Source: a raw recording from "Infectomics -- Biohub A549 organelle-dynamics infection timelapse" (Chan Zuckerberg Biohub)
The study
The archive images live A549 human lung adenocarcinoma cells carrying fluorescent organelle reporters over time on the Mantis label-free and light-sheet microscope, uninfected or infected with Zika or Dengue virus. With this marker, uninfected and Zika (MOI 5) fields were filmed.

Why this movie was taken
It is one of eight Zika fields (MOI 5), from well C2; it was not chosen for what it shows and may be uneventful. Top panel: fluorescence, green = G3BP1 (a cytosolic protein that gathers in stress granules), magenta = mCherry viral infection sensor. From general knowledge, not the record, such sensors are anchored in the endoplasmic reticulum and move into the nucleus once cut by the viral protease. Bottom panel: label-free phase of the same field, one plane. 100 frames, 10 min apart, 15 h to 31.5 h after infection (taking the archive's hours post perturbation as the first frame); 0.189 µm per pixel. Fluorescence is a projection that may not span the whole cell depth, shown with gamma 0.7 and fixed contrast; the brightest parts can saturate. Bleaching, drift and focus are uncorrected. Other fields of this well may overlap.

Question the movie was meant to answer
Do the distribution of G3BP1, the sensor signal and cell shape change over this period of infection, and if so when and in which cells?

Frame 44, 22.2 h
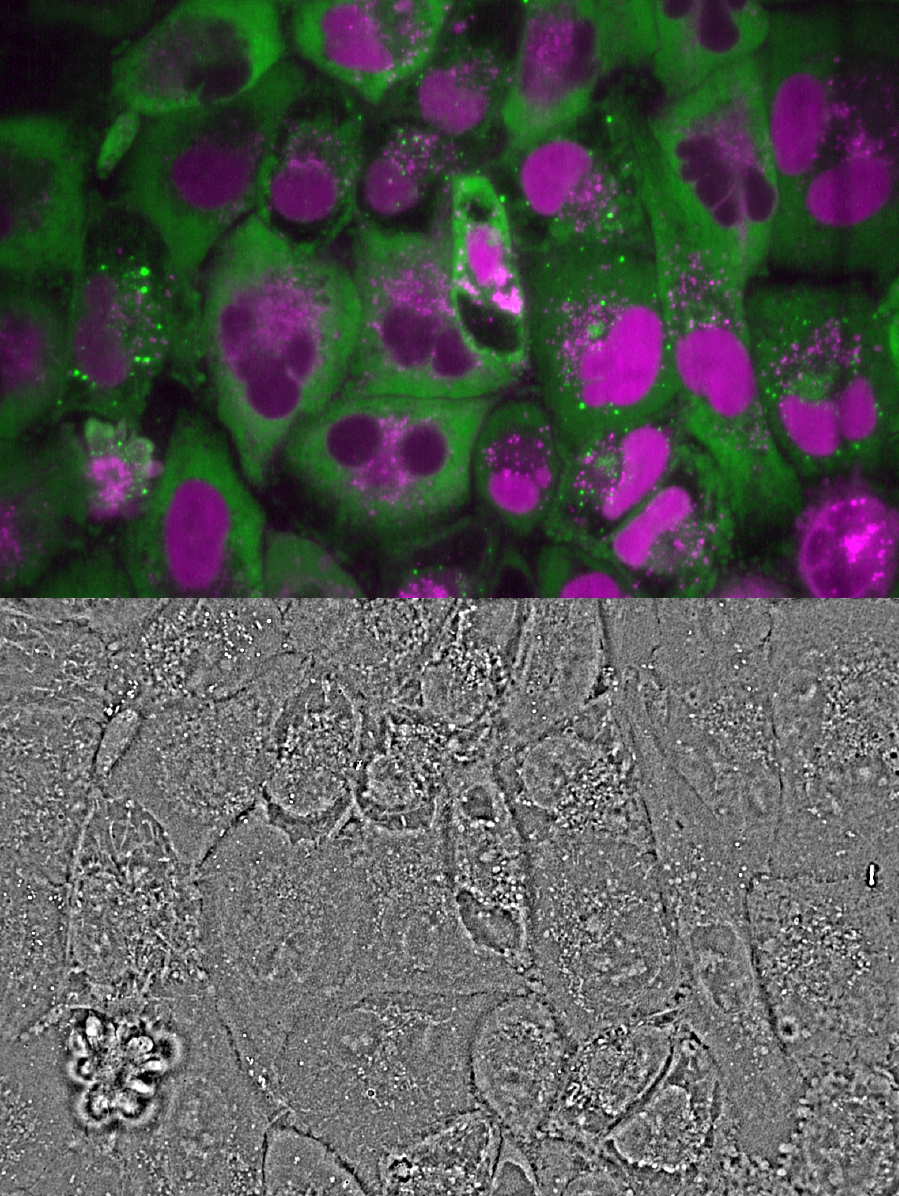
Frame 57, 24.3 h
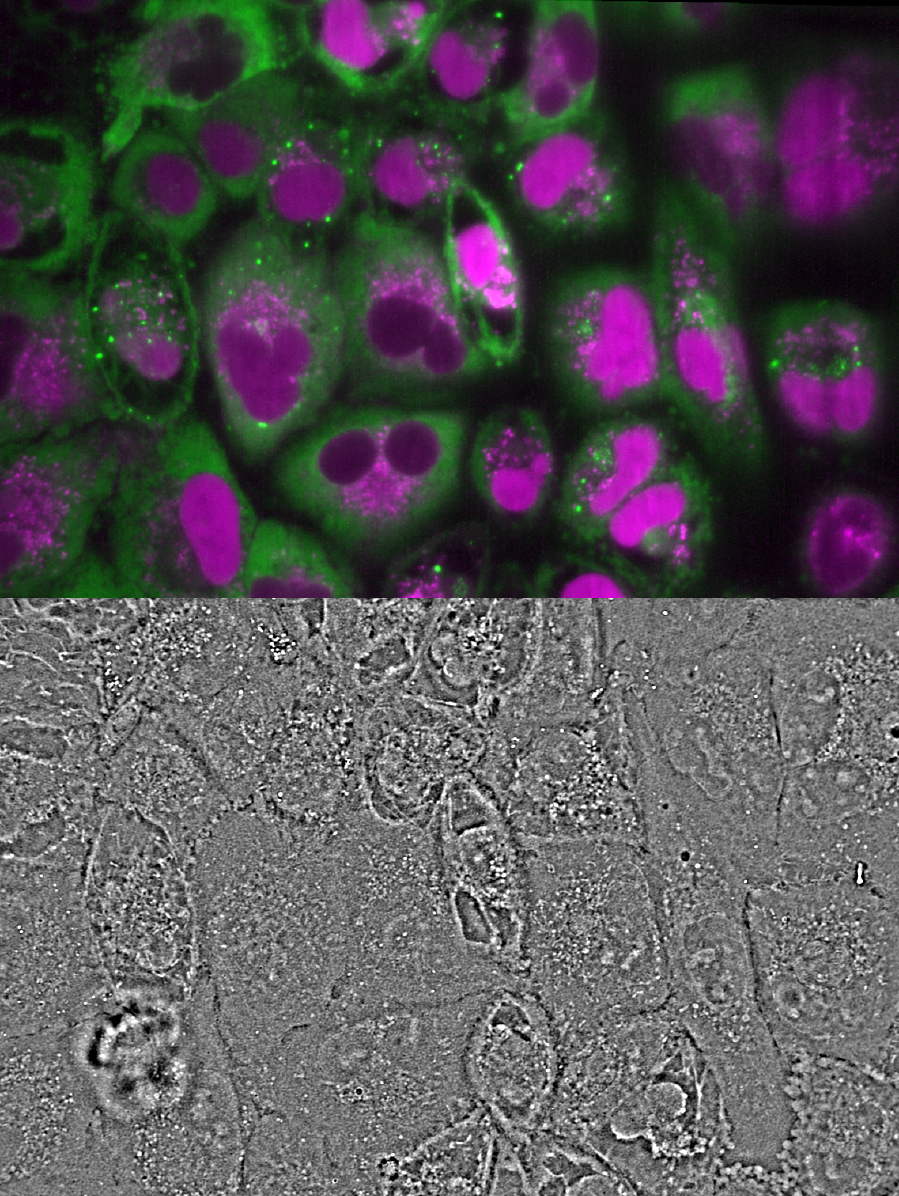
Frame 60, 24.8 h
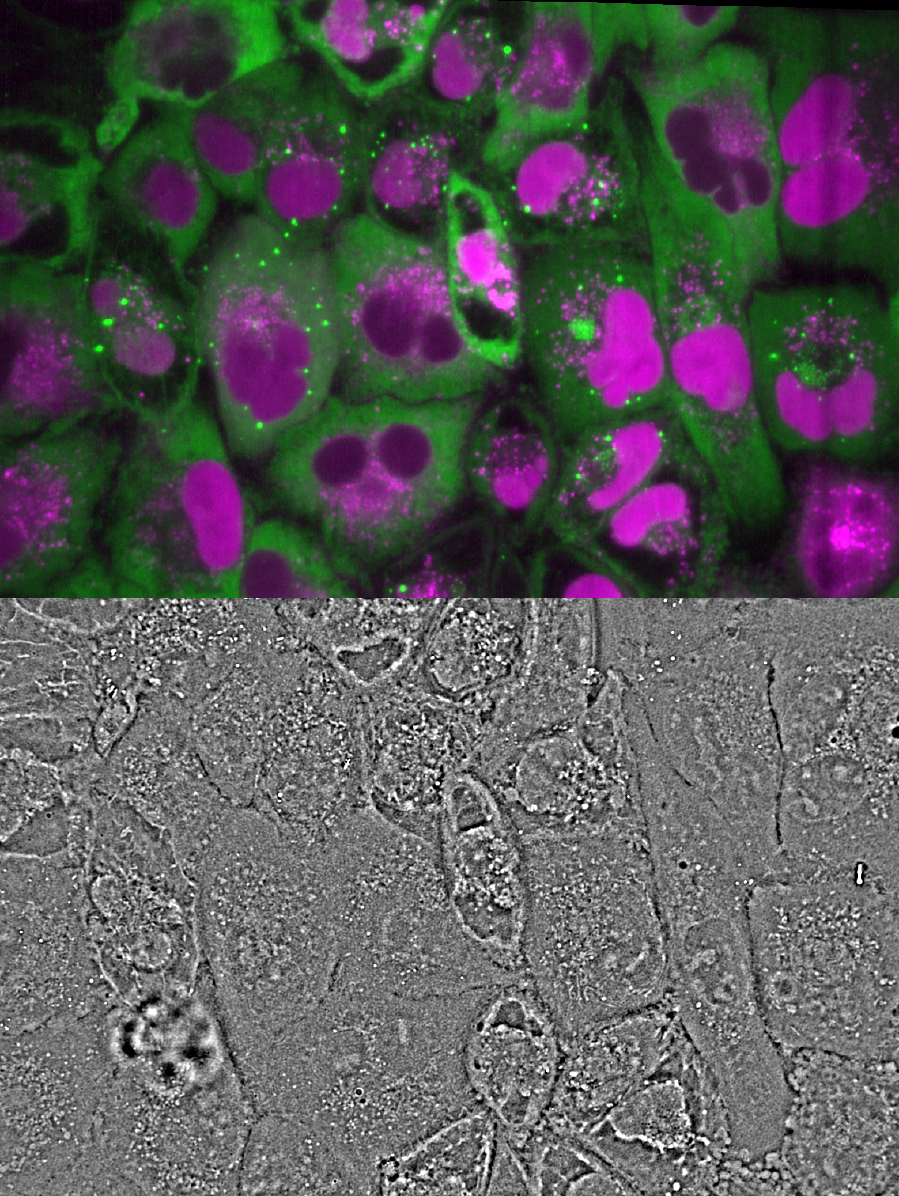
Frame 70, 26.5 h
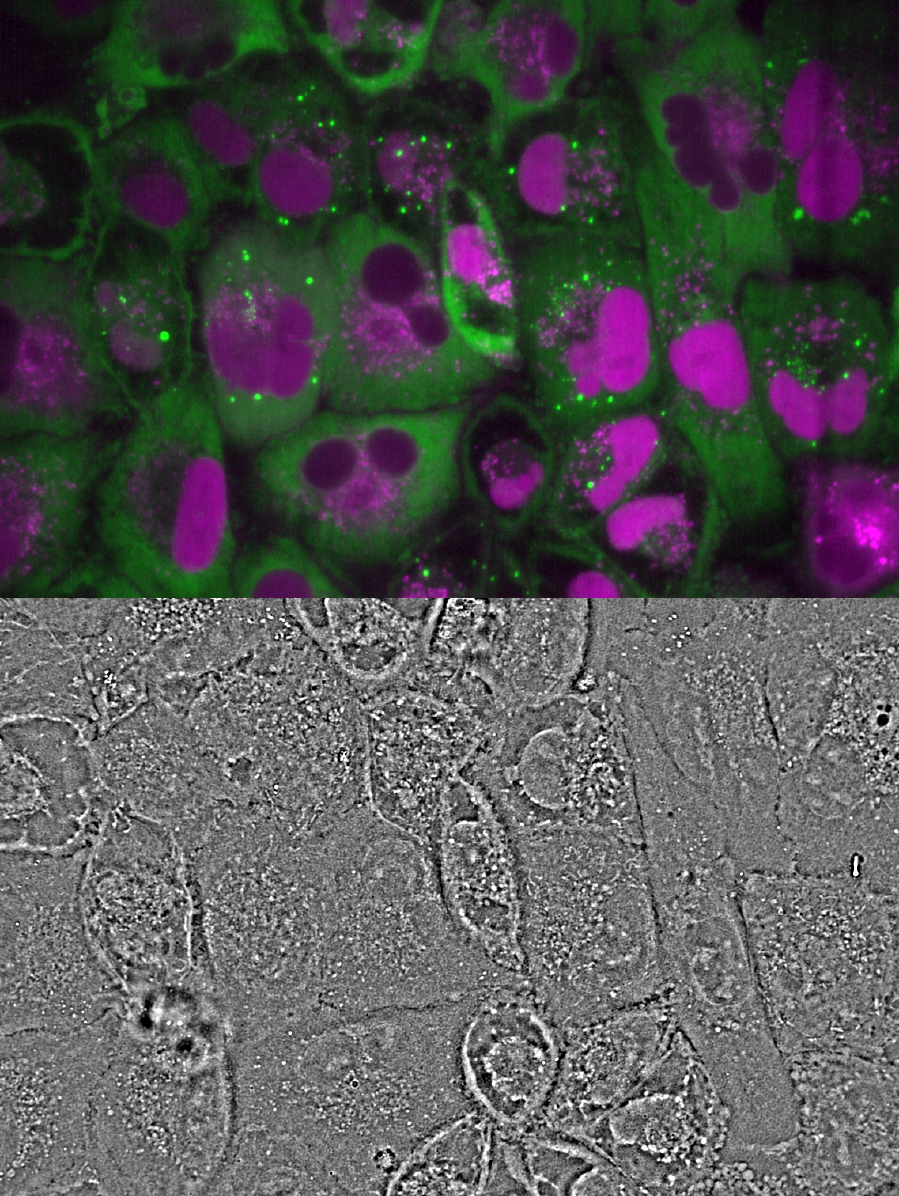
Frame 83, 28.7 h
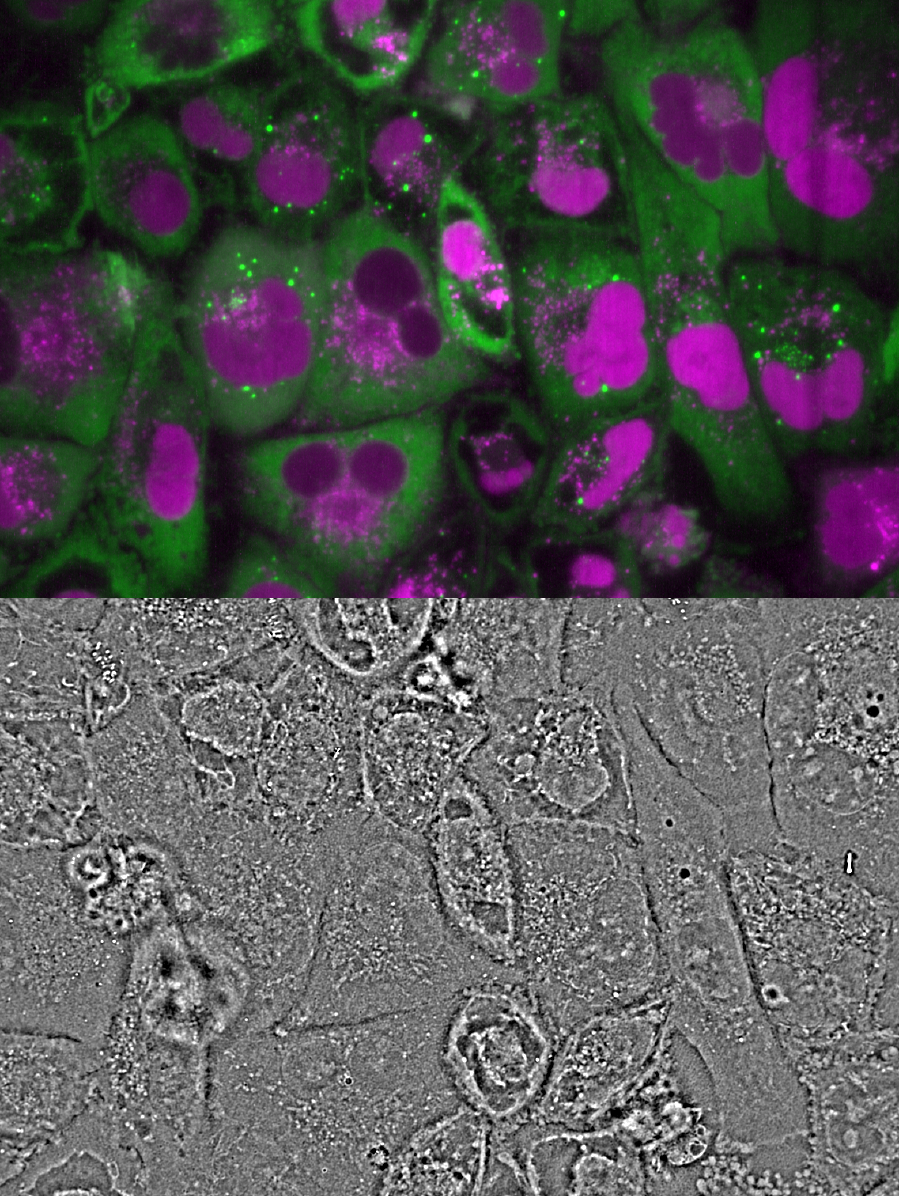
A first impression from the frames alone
Nuclear sensor entry precedes G3BP1 condensation by hours, with a variable lag. Seen: the lobed cell left of centre brightens in its nucleus from about 22 h and forms foci at 23.5 h. The multilobed upper-right cell brightens from about 27.5 h and forms foci near 30.7 h. The paired-nucleus cell fills after about 28 h without foci by 31.5 h. Inference: protease activity marks an early stage, and stress sensing has a threshold reached later. The different lags (roughly 1.5 h and 3 h) could reflect replication rate, cell volume or PKR level.

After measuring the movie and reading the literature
Sensor entry precedes G3BP1 foci in two cells
In the two Zika-infected lung cells where both steps were clearly caught, the infection sensor began filling the nucleus about 1 to 3.7 hours before the protein G3BP1 abruptly gathered into dots, and a third cell filled its nucleus without dots by the end of the movie.

The tests that would establish mechanism could not be run: there is no inhibitor, no PKR or RNase L knockout, no second marker and no independent well carrying the sensor. What follows is timing in very few cells.

These Zika-infected A549 cells carry a red sensor that enters the nucleus and green G3BP1 that can gather into cytoplasmic foci. The first reader named three cells, and all three behave as described. In two of three both events are visible, sensor first. The lobed cell's nucleus begins to rise at 21.5-22.7 h and foci appear at 23.5 h; the multilobed cell's rises from 27.0-27.7 h and foci appear at 30.7 h. In the third, the paired-nucleus cell, the rise starts at 27.5-29.3 h without sustained foci by 31.5 h. The sensor climbs over hours; the foci appear within one or two frames.

Red brightness swings together across nuclei. A neighbouring nucleus that never converts stays flat or falls, and all three rises survive division by it. Division by a bright, itself rising nucleus leaves smaller rises.

The other fields do not add clean cases. Several cells there have bright nuclei before foci, which is compatible but cannot date onset. Two apparent rises before foci (t, u) nearly vanish against a bright reference. One cell makes a transient burst at 19.0 h with its raw nuclear signal barely up, but its normalised signal steps up almost two hours earlier; it counts for neither side. No sensor-bearing cell was clearly reversed. Uninfected cells, sampled at four frames, show neither change.

The fluorescence is a projection that may miss depth, frames are 10 min apart and some are defocused, so early or out-of-plane foci could be missed and the lag overestimated. This is unlikely to create the sudden cell-wide appearance, because neighbours' foci were visible in the preceding frames. In the multilobed cell an adjacent cell pair broke up three frames earlier, so its foci may have an outside trigger.

"By hours" therefore rests on one cell at about three hours and one at one to two. Part of the lag may be detection: a cumulative sensor against a thresholded spot count. Replication rate, volume and PKR as causes are untested, and the foci could be stress granules, viral-RNA condensates or RNase L bodies, known in A549.

The record has no paper. The nearest opened work films a nuclear Zika protease reporter in A549; late PKR-dependent eIF2alpha phosphorylation is known in populations. What remains new is the paired timing in two cells, plus one censored.

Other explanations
1. Detection bias (0.35): a cumulative sensor may cross detection before a thresholded spot count. For: onset shifts by 4-11 frames with criterion. Against: foci are absent by eye until the switch frame.

2. Foci are RNase L-dependent bodies rather than stress granules (0.4 for many foci). For: small, round, abrupt foci in A549, as in PMC7008361. Against: some dissolve within an hour or so (b, pair L). No marker to decide.

3. Only shared progression with infection age, no causal order (0.3). For: two informative cells, many nuclei already bright at 15 h. Against: none of the rest is clearly reversed.

4. Neighbour death as the trigger in B (0.15): the adjacent pair L breaks up by frame 92, three frames before B's foci at 95. Then B's lag would not measure an internal clock. A has no such event noted.

5. Illumination, focus or bleaching (0.05): shared swings exist, but D does not rise.

6. Leakage from a damaged nucleus (0.05): A and B stay intact after the rise.

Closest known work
Nearest opened: PMC5850402 (passages): A549 cells with a Zika protease reporter moving to the nucleus, filmed every 10 min and related to cell death. Same cells, virus and readout; no granule marker seen in the passages read.

PMC10653888 (passages): in Zika-infected A549, eIF2alpha phosphorylation after 12 h, peaking at 24 h, PKR-dependent, after infectious virus is already detectable. Same order in populations; no live lag seen.

PMC7008361 (passages): live RNase L bodies in A549 after poly(I:C); similar foci, different trigger, no viral sensor.

PMC6613768 (passages): G3BP1 in Zika replication complexes, Huh7. PMC5531678 (passages): Zika blocks arsenite-induced granules.

Abstracts only: PMC9640912, PMC10830107, PMC8177694, PMC13288479.

Left as new: paired timing of the two readouts in single live cells, in two cells plus one censored.

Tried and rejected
- Automatic nuclear masks and foci counts (a check gave no output) drifted or merged cells; replaced by hand-anchored discs and frame-by-frame images.
- t and u (field_C_2_000000) as sensor-first cases: raw red rises before foci at frames 35-37 (t 0.10 at 19 to 0.19 at 34; u 0.15 to 0.27), but always-bright w rises in parallel (0.29 to 0.46), so the ratios barely move (t 0.34 to 0.41, u 0.52 to 0.59; arithmetic on). Against dim cell p, t does rise. Withdrawn as support.
- e: the early track is off the cell (0.02 at frames 3-10); its onset is not usable.
- w as a very long lag: nucleus bright by frame 4 and spots seen only late (frames 91-97), but its automatic count also jumps near 57 and from 78. The earlier "more than 12 h" is withdrawn as a measured lag.
- c (field_C_2_000001): nucleus rises by 77-78, but the burst at 81-84 is largely in a brighter neighbour. f: foci not scored. p, q, r: dim, no clear cell-wide foci, though automatic counts rise late. x lacks the sensor and forms foci.
- M and K: nuclei bright from the start; foci counts too noisy to use.

